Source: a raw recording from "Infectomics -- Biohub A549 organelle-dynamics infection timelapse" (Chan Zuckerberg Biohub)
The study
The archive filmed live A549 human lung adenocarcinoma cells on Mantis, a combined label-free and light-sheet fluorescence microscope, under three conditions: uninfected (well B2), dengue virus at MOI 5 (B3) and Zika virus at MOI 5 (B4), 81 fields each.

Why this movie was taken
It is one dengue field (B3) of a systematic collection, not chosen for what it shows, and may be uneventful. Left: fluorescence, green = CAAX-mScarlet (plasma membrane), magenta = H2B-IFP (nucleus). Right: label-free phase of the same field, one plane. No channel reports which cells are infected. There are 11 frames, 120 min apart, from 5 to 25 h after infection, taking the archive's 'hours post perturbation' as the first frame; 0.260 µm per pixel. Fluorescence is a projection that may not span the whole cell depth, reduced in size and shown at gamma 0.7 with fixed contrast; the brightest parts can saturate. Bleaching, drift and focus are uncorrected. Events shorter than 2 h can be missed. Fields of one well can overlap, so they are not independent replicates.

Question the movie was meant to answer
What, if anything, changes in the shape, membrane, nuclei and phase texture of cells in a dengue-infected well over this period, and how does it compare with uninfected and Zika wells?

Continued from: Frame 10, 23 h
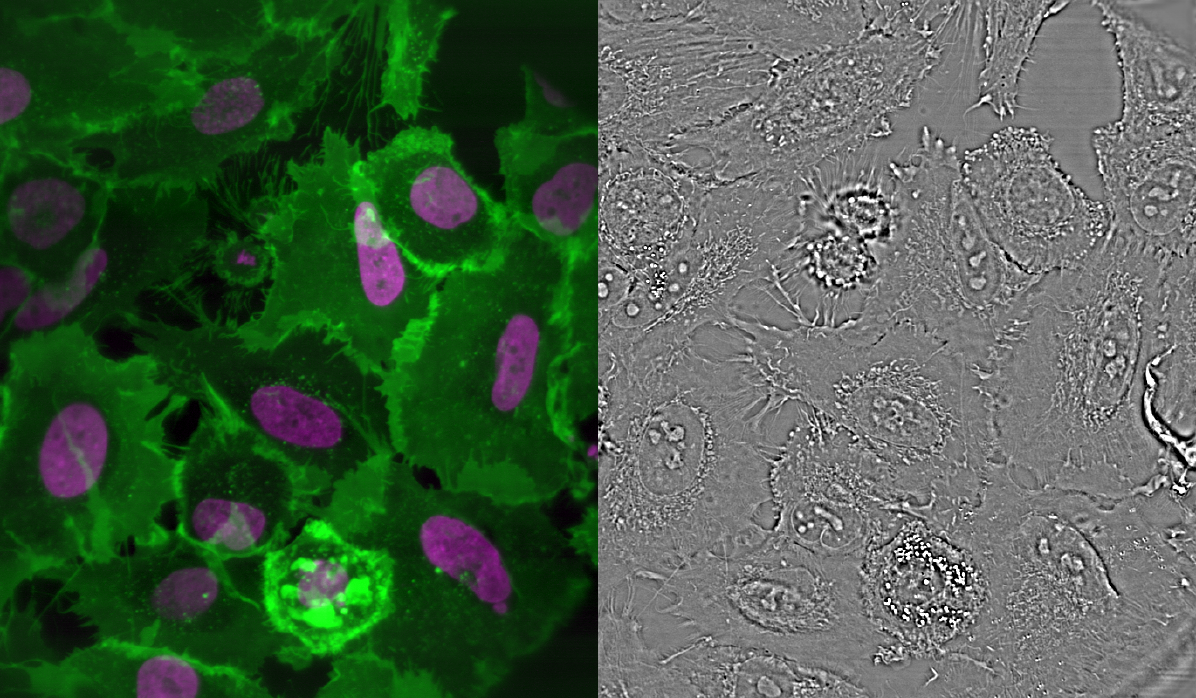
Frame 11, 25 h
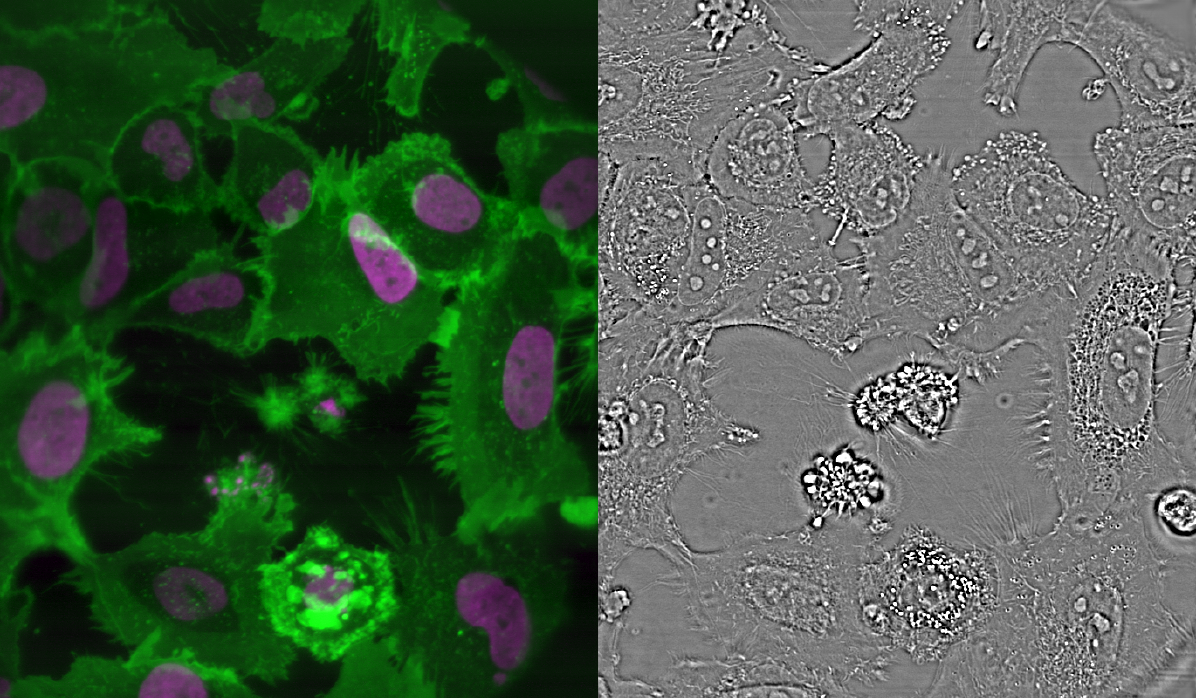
The sheet has lost local integrity: at least one cell is dying, probably by apoptosis. The CAAX-rich cell's upper-left neighbour had a single nucleus at 23 h; its chromatin is now many small H2B bodies in a contracted, blebbing remnant, as expected of caspase-driven fragmentation. The cell that occupied the centre has also withdrawn into two rounded, granular bodies on radiating fibres, one holding a compact, jagged H2B mass. This resembles the pair seen at 23 h, so cytokinesis is as plausible as death. With both cells gone from the sheet, cell-free area has risen from about 4 to 10% of the field, and neighbours border the gap with retraction fibres.

Around the site of the earlier pair and the granular nucleus, four flattened cells now carry intact nuclei of about 135 to 160 µm², against about 235 and 200 µm² for the two earlier nuclei. Two completed divisions explain this best, although lineages cannot be followed across 2 h.

The right-hand cell's perinuclear cytoplasm has newly filled with vacuoles. Their lumens are dark in phase, where dense nucleoli are bright, which favours fluid-filled swollen ER or endosomes over lipid droplets. A rounded, CAAX-rich body lies at the right border.

The micronucleus is still beside its nucleus, right of the CAAX-rich cell, which is little changed. Late dengue cytopathology could contribute to the death and vacuolation, but no infection marker shows it.

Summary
A549 cells hold a loose epithelial sheet by adhesion while actin-driven protrusion and retraction let them migrate. From 5 to 19 h this field mainly showed that turnover: cells spread, exchanged neighbours and closed gaps, while nuclei bent and often recovered. A granule-packed, CAAX-rich cell was already abnormal at 5 h and stayed attached throughout.

At 21 h the large upper-edge cell withdrew on retraction fibres. At 23 h one cell formed paired rounded bodies and a nearby nucleus took on a prophase-like granular texture; by 25 h four smaller, intact nuclei lay where those two had been, so two divisions are likely.

By 25 h the sheet had reopened around two sites. One cell's chromatin had fragmented and it is probably apoptotic. The cell that had migrated into the centre by 21 h became a second pair of rounded bodies, dividing or dying. A right-border cell rounded from 23 h, fate unknown, and the right-hand cell became vacuolated at 25 h. The micronucleated cell survived.

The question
The movie answers the question partly. Membranes and nuclei changed shape throughout, mostly in ways that migration explains (5 to 21 h), and granular margins came and went. The clear late changes are nuclear fragmentation, perinuclear vacuoles and the gap: cell-free area fell from about 19% to 4% by 19 to 23 h, then rose to 10% at 25 h.

In three uninfected fields from the same experiment the sheet closed to under 1% and did not reopen; one Zika field stayed near 1.5%. A second dengue field reopened from about 6% at 21 h to 9% at 25 h, with several blebbing remnants. Late loss of cells is therefore a lead for dengue. But fields are few, the dengue fields began sparser, one well stands for each condition, and uninfected fields also contain some granular cells and refractile remnants. No marker identifies infected cells, so attribution to dengue remains unproven. Division continued in the uninfected fields and probably here too.

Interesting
1. The right-hand cell's perinuclear cytoplasm filled with vacuoles between 23 and 25 h around an intact nucleus. Their dark lumens favour swollen ER or endosomes over lipid droplets. No similar cell was evident at 25 h in the other fields examined. In other work Zika causes paraptosis-like vacuolation (PMC7508361) and dengue activates the unfolded protein response in A549 cells (PMC2045667). I am confident of the texture change, not its origin. ER and endosome markers with viral NS3 or dsRNA staining would test it.

2. The CAAX-rich cell survived 20 h with refractile granules and, from 13 to 15 h, large CAAX-rich bodies. It may be stressed, senescent or debris-laden; since it was abnormal at 5 h, dengue is an unlikely sole cause. Lysosome, lipid and senescence stains, and its frequency in uninfected wells, would help.

3. A small H2B body separated from its nucleus, returned to touch it at 21 h and stayed beside its tip to 25 h as a distinct body, very probably a micronucleus that did not fuse. Three-dimensional imaging with a lamin marker would confirm this, and cGAS labelling would show whether its envelope ruptures.

